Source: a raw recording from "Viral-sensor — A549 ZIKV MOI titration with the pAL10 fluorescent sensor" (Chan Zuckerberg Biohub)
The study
Live A549 human lung adenocarcinoma cells carrying the fluorescent Zika-virus sensor pAL10 were imaged over time on a Dragonfly confocal, in an uninfected well (03) and in wells given Zika virus at MOI 5, 1 or 0.2 (04, 05, 06), 16 fields each. It is part of a viral-sensor timelapse effort.

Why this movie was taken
It is one field of the lowest-dose well (MOI 0.2), not chosen for what it shows. Left: GFP sensor fluorescence (white). Right: reconstructed label-free phase of the same field, one plane. From general knowledge, not the record, such sensors are anchored in the endoplasmic reticulum and move into the nucleus once the viral protease cuts them. 100 frames, 30 min apart, 0 to 49.5 h after the first frame; time since infection is not recorded. 0.412 µm per pixel. Fluorescence is a projection that may miss part of the cells' depth, reduced in size, with fixed contrast and gamma 0.7; the brightest parts can saturate. Bleaching, drift and focus are uncorrected. Fields of one well may overlap, so they are not independent replicates.

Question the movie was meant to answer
At this dose, do the sensor's brightness or location, or the cells' shape, number and behaviour, change over time, and if so when and in which cells?

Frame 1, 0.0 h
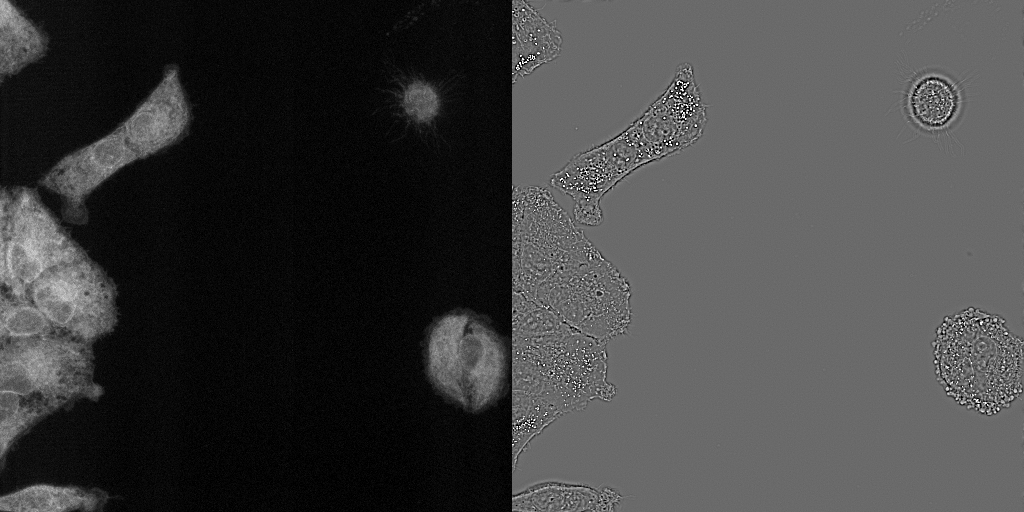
These A549 lung epithelial cells carry a reporter for Zika protease activity. Zika replicates on endoplasmic reticulum (ER) membranes, where NS2B-NS3 cuts the viral polyprotein. Sensors of this type are held at the ER by an anchor, and cleavage frees the GFP to enter the nucleus, so a shift from ER to nucleus would report viral protein production in that cell. At MOI 0.2, an average of one infectious particle per five cells, Poisson statistics predict that about 18% of cells are infected at first, so later conversions could come from spread.

For now the sensor looks largely uncleaved. In the cell island it fills a mesh-like cytoplasm and outlines the nuclei with bright rims, as expected of ER continuous with the nuclear envelope, while most nuclear interiors are dimmer than the cytoplasm around them. The faint nuclear signal may be ER above and below, collapsed by the projection, so it is not evidence of cleavage. This does not rule out early infection, since protease must accumulate first.

The island cells are spread and in contact, facing open substrate, and an elongated neighbour shows two nuclei, either a binucleate cell or two joined cells. One isolated cell is rounded on radiating retraction fibres, which fits mitosis or detachment. Another is discoid with a granular margin and dark clefts beside its nucleus, of uncertain meaning.

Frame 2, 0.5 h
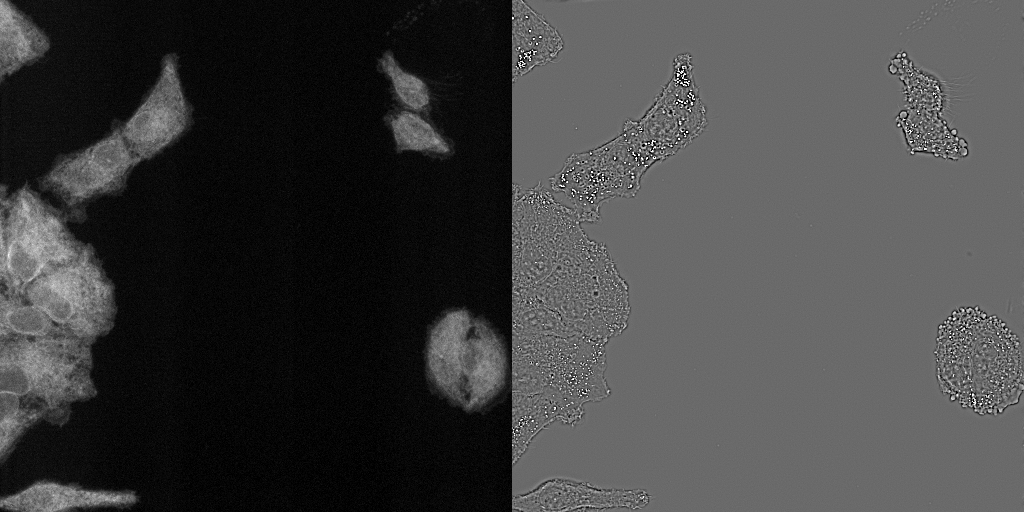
The isolated rounded cell was in mitosis: within 30 min two smaller cells, joined end to end, occupy its place, which settles the earlier choice between mitosis and detachment. Both daughters are already flattening, with blebs at their far ends, as is common when cortical tension relaxes after cytokinesis. Some retraction fibres persist on one side; in other cells such fibres keep mitotic cells anchored and guide respreading. Each daughter carries sensor signal, consistent with the ER being shared between them. Their nuclei are poorly resolved from the surrounding ER in these compact cells, so this is not evidence of cleavage.

The elongated neighbour now has a narrowed boundary between its two nuclei, favouring two joined cells, perhaps recent sisters, over one binucleate cell. The lowest cell has pushed a long, thin process onto open substrate. The discoid cell keeps its clefts. Island nuclei remain dimmer than the surrounding cytoplasm, so no cell shows clear sensor conversion.

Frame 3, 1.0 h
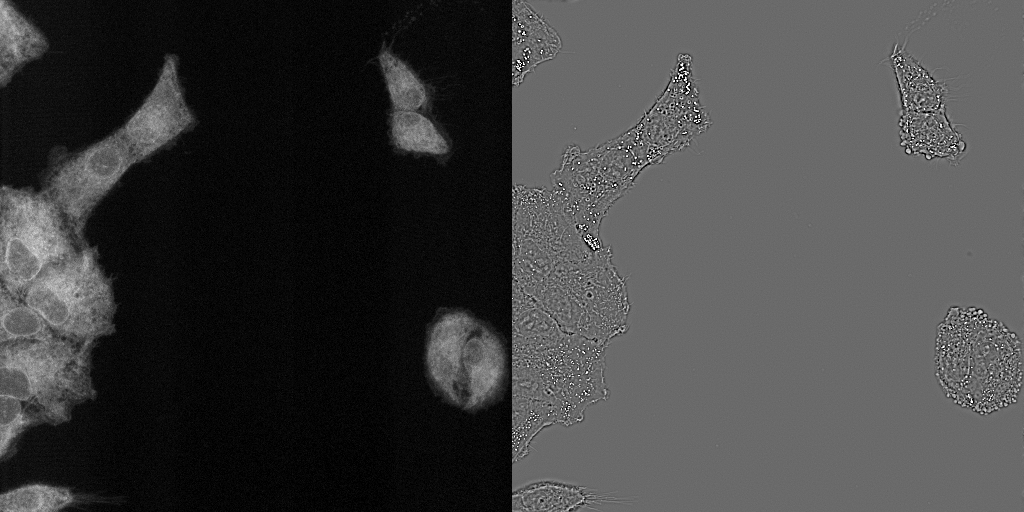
The sparse cells are remodelling their adhesions within half an hour, with no sign of sensor cleavage. The lower cell of the elongated pair has extended a tapering arm down to the island's edge, closing most of the gap between them; the frames show apposition, not whether junctions have formed. The lowest cell has done the reverse: its long process has withdrawn, leaving fine fibres on the substrate. That looks like a failed protrusion or a released tail, probably pulled in by actomyosin once its adhesions gave way.

The mitotic daughters keep respreading: most blebs are gone, consistent with the cortex re-anchoring to the membrane, and the upper one is tapering toward the trail of fibres beyond it. In the discoid cell, the dark cleft now curves around a clearer nucleus and a matching line crosses the body in phase, so it may be two closely pressed cells.

Island nuclei stay dimmer than the cytoplasm inside sharp ER-continuous rims, arguing against conversion there.

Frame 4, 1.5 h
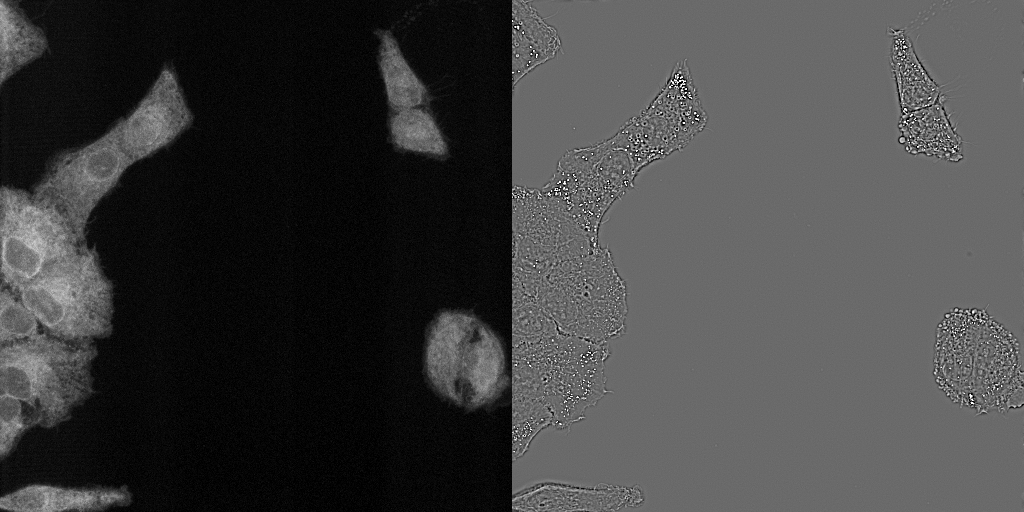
The elongated pair is joining the island more fully. The lower cell's narrow arm has broadened into a sheet of ER-filled cytoplasm along the island's margin, while the upper cell's free tip has drawn back slightly, so the pair has shifted inward as it gained contact. This probably reflects adhesion growing at the shared border as the free end shortens, though junctions cannot be seen directly.

The lowest cell has protruded again on the side where it had just withdrawn, and the sensor fills this broader extension, so ER has followed it out. That favours cycles of protrusion and retraction over the released tail suggested at 1.0 h. The upper mitotic daughter has lengthened into a taper, and the sisters remain joined across a sharp boundary.

The upper nucleus of the elongated pair now has a clearer rim, without an accumulation inside. Island nuclei also remain dimmer than the surrounding ER, so no cell yet shows convincing protease cleavage.

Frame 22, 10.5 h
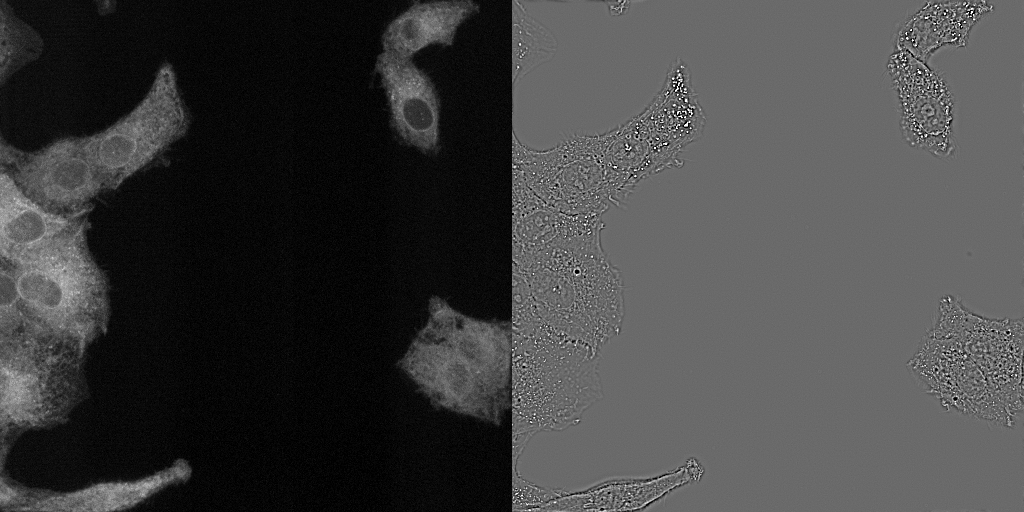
Over these nine hours the cells spread and migrated, but none clearly converted its sensor. The discoid body behaved as two cells: between 3.0 and 4.5 h its two nuclei, separated by an S-shaped border, turned about each other by roughly 100°, as coupled cells confined to one patch often do. The turning has since given way to spreading, the long clefts have gone, and the body is now a broad, angular sheet holding two nuclei. They may be sisters; a single binucleate cell is less likely.

The daughters at the mitotic site have flattened and grown and now meet only at a narrow neck. Flattening has also resolved their nuclei: the lower one is distinctly darker than its ER-filled cytoplasm, strong evidence against much cleaved GFP in that cell. The elongated pair borders the island broadly. The island's lower cell has thinned at its margin into an open ER mesh; its bright centre lacks a nuclear rim, so it is probably dense ER. The lowest cell has lengthened to a blunt tip.

Visible nuclei remain no brighter than the surrounding cytoplasm. With infection time unknown, these cells could be uninfected or still below detectable protease activity.

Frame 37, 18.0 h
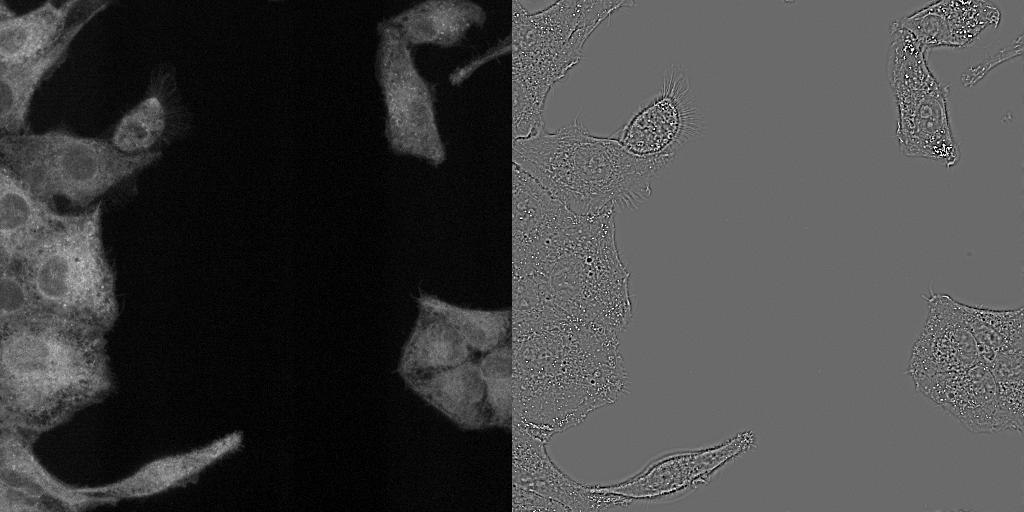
Both cells of the former discoid sheet have divided almost together, making four. At 13.0 h one had drawn in around a sensor-poor central band, as when a mitotic spindle and chromosomes exclude ER; by 13.5 h it was two round daughters while its partner rounded on retraction fibres, and by 14.0 h the partner had split too. Such synchrony fits the pair being sisters. The four have respread as a tight cluster with dark borders between them.

The upper cell of the elongated pair has now rounded, spread at 17.5 h but compact at 18.0 h, with retraction fibres fanning from its former edge. A dark, ER-free centre makes mitotic entry likely. Another cell rounded above the island at 16.0 h, partly out of view, and others have moved in there. The lowest cell is a spindle trailing a thin tail.

In the island's middle cell, the nucleus is kidney-shaped around dense ER. In A549 cells, Zika replication vesicles do cluster on one side of the nucleus (PMC13288479), but the centrosome and Golgi of uninfected migrating cells can indent nuclei too. This nucleus stays dimmer than that ER, so there is no evidence of cleavage. Nuclei in the cluster and the lower daughter brighten and darken between neighbouring frames, more like focus than conversion.

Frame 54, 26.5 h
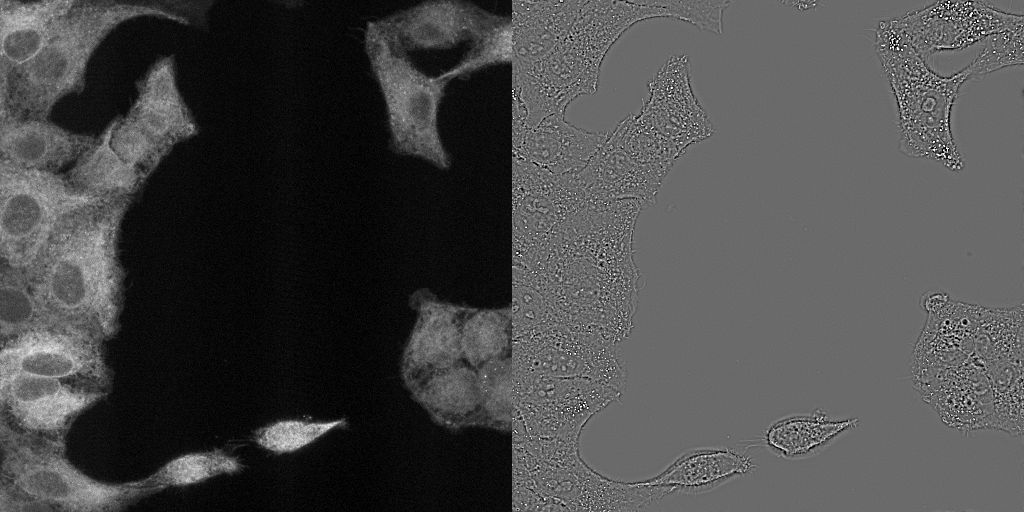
The field is now growing by division, with four mitoses in four hours. The rounded upper cell of the elongated pair split by 18.5 h. Its lower partner rounded at 19.0 h and split by 19.5 h. The island's lower cell contracted off a fan of retraction fibres at 20.0 h, its sensor excluded from the chromosome region, and became two by 20.5 h. The lone spindle rounded and split by 22.0 h. All the daughters respread within a few hours, so these roundings were mitotic, not cytopathic.

The pair's daughters lie as a chain of small cells beside the island, and the island sisters sit side by side with sharp ER rims and a border between them. The spindle sisters parted by 22.5 h, one keeping a base in the island, the other isolated. They meet again at 26.0 h and part by 26.5 h without a lasting junction. Their brightness probably reflects their compactness.

Most resolved island nuclei remain darker than their ER, arguing against conversion. In the four-cell cluster the bright rounded regions largely match granule-packed cytoplasm, while the nuclei lie toward the cluster's middle, so thick ER is the likelier reading. Vacuole-like bodies and a corner protrusion there could reflect stress with or without infection.

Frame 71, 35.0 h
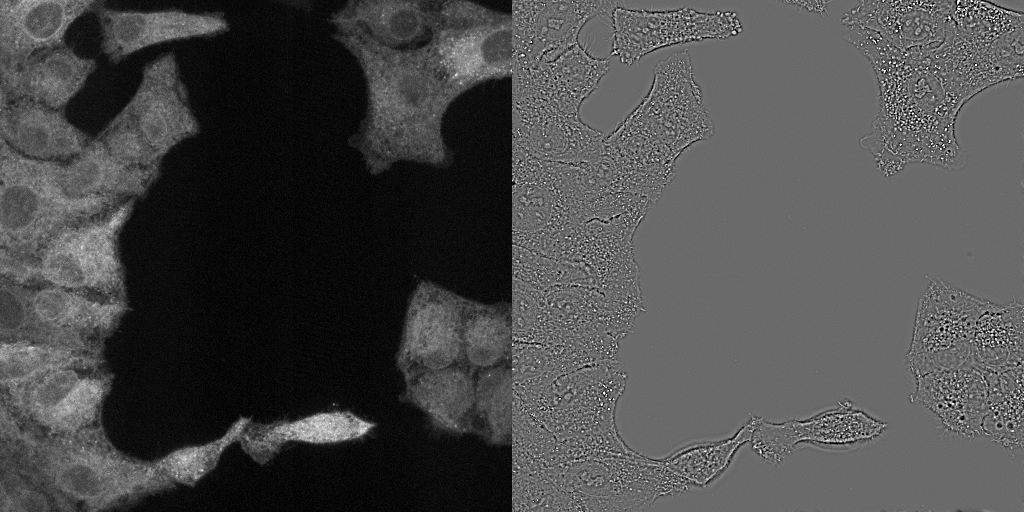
Two more divisions have reshaped the left side. The island's middle cell, with the indented nucleus, rounded at 32.0 h around a dark chromosome region and was two cells by 32.5 h; they now stand side by side as narrower cells, and each nucleus is no brighter than its ER. So the earlier indentation did not prevent a normal mitosis, which weakens the idea of a viral compartment there. Above the island, a cell with a long process withdrew it at 32.0 h, rounded at 32.5 h and had split by 33.0 h. One daughter rejoined the sheet and the other stretched out over the old process's path, so the gap between them opened with the division.

The spindle sisters still form no durable junction, and the brighter one keeps reversing its polarity, roughly every 1.5 h per cycle. Its lamella faces the neighbour at 33.5 h, is gone by 34.0 h, appears on the far side at 34.5 h with fibres bridging the gap behind, and faces the neighbour again by 35.0 h. Contact may trigger retraction, but alternation between competing Rac-driven fronts could do this alone.

The cluster of four holds more vacuole-like bodies. Its bright regions are granular cytoplasm; the resolved nuclei beside them carry about 0.65 to 0.7 of that signal, which argues against conversion.

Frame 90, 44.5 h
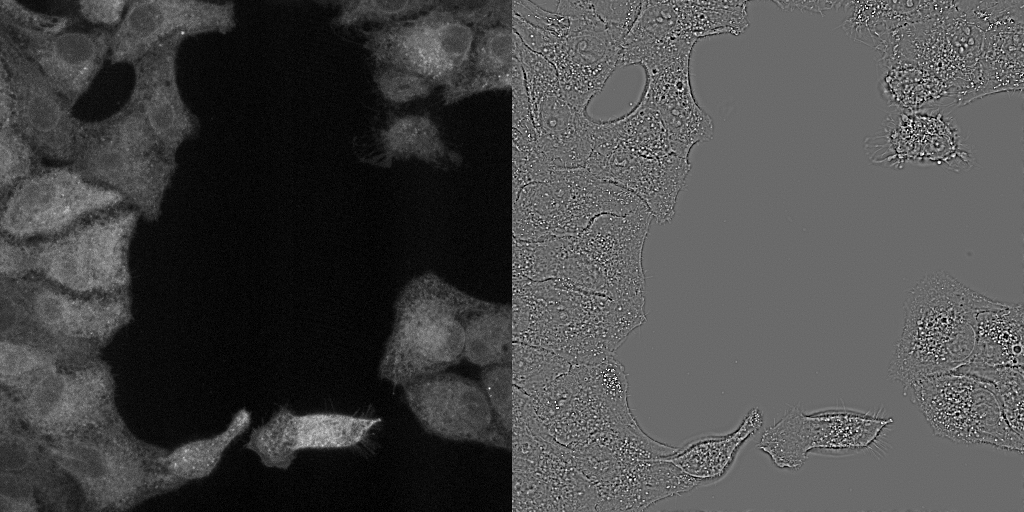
Two neighbours in the upper group have divided within about an hour. The granular cell rounded on retraction fibres at 43.0 h and by 43.5 h had a sister beside it at the edge of view; both have respread around nuclei darker than their ER. The cell below narrowed at 44.0 h around a dark, ER-free chromosome region, and by 44.5 h it is two compact, granular daughters end to end over fibres. So the apparent collapse is cytokinesis, not cytopathic retraction. This cell descends from the first mitosis, giving it an interval of about 44 h between divisions. A large cell of the upper island also rounded at 41.5 h and was a smaller cell by 42.0 h, probably a division with one sister out of view.

The brighter spindle still cycles, now nearer every 2 h. It touches its neighbour at 43.0 h, faces away at 43.5 and 44.0 h, and faces back by 44.5 h. The returning lamella grew with no contact visible on either side, which favours internal polarity switching, though contact may still bias it.

The island has reconnected to the elongated cell above, enclosing the gap. Sensor signal is dimmer; bleaching could explain this, since uninfected wells dim too. In the four-cell cluster, nuclei carry about 0.7 to 0.8 of the signal of the granular cytoplasm beside them, so they have not filled with cleaved GFP.

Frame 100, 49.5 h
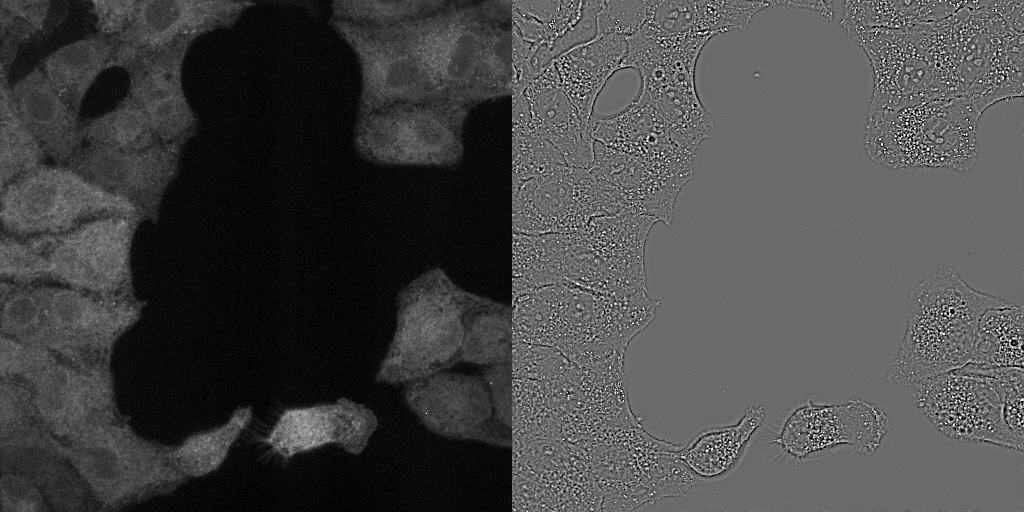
The daughters of the division at 44.5 h have respread and rejoined the upper group. At 45.0 h a thin bridge still linked them; by 46.5 h each had a small nucleus darker than its ER, and they now lie one above the other as broad sheets, so both survived. In the island, a dim cell at the edge of view pulled away from its neighbours at 45.5 h, was rounded at 46.0 h and had respread by 47.5 h with a smaller nucleus, closing the gap it had opened. That is probably another mitosis with one sister out of view.

The brighter spindle's reversals have become regular. It meets its neighbour at 45.0, 47.0 and 49.0 h and faces away half an hour after each, leaving retraction fibres behind, about 2 h per cycle. Contact inhibition fits each turn away, but the turns back begin without visible contact, so an internal Rac–Rho oscillator biased by contact is plausible. The neighbour barely moves.

The island still borders the open space in smooth concave arcs, and a gap has opened among its upper cells.

Resolved nuclei remain darker than the ER. In the vacuole-bearing cells the bright centre is granular cytoplasm, and the nucleus beside it carries about 0.7 of its signal. This field ends without detectable conversion, which does not exclude infection below the sensor's threshold.

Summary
These A549 cells carry an ER-anchored reporter designed to release GFP to the nucleus when Zika's NS2B-NS3 protease cuts it. In this field the reporter stayed in the cytoplasmic ER for 49.5 h while the cells kept moving and dividing. Eleven divisions end in visible daughters: one at 0.5 h, both cells of the discoid body at 13.5 and 14.0 h, both cells of the elongated pair at 18.5 and 19.5 h, an island cell at 20.5 h, the spindle at 22.0 h, two more on the left at 32.5 and 33.0 h, and two in the upper group at 43.5 and 44.5 h. Cells also rounded at 16.0, 41.5 and 46.0 h with one probable sister out of view. Daughters respread and survived, so the roundings were mitotic rather than cytopathic. One daughter of the first division divided again after about 44 h. The brighter of the two spindle sisters kept reversing its polarity through the last frame.

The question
In this field, sensor location did not change. In the vacuole-bearing cluster, the most doubtful cells, nuclei carried about 0.65 to 0.85 of the signal of the adjacent granular cytoplasm from 35.0 to 49.5 h. Converted nuclei are unmistakable elsewhere: in other fields of this well and in an MOI 1 field they commonly reach four or more times their surroundings late in the movie, in cells whose cytoplasm has emptied. None appears here. Sensor brightness fell by about half over the movie; two uninfected fields fell by roughly a third, so bleaching or other shared causes probably explain most of the loss. Cell number and crowding rose through division plus some immigration, and no cell death was evident. The virus therefore reached this well, but these cells show neither sensor conversion nor a clear viral effect. Infection below the sensor's threshold remains possible, since the time since infection is unknown and nothing stains viral protein.

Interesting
1. The brighter spindle cell's reversals grow regular: about 1.4 h per cycle before 36 h, then about 2 h, with contact on its sister at 43, 45, 47 and 49 h and a turn away after each. Turns back begin without visible contact. In melanoma cells, competing lamellipodia also oscillate out of phase, explained by Rac–Rho competition coupled to matrix adhesion (PMC5436877). The reversal is certain, the mechanism is not, and 30 min sampling could distort the shorter period. Imaging every minute with Rac and RhoA biosensors, with and without the neighbour, would test it.

2. Granules and vacuole-like bodies accumulate in the four discoid-derived cells. Zika induces vacuoles in neural progenitors (PMC9555206), but similar granule-packed cytoplasm fills many uninfected cells late in this experiment, so a viral cause is unlikely for the granules and unproven for the few large vacuoles. Lipid and lysosome dyes with viral envelope staining would separate these.

3. The island gains cells, yet its front advances only about 12 µm in 49.5 h, and its ruffled, bulging edge becomes smooth concave arcs. Contractile actin cables may hold it taut. Confidence is moderate for the shape change, low for the cause. F-actin and phospho-myosin staining, or laser-cutting an arc, would test this.

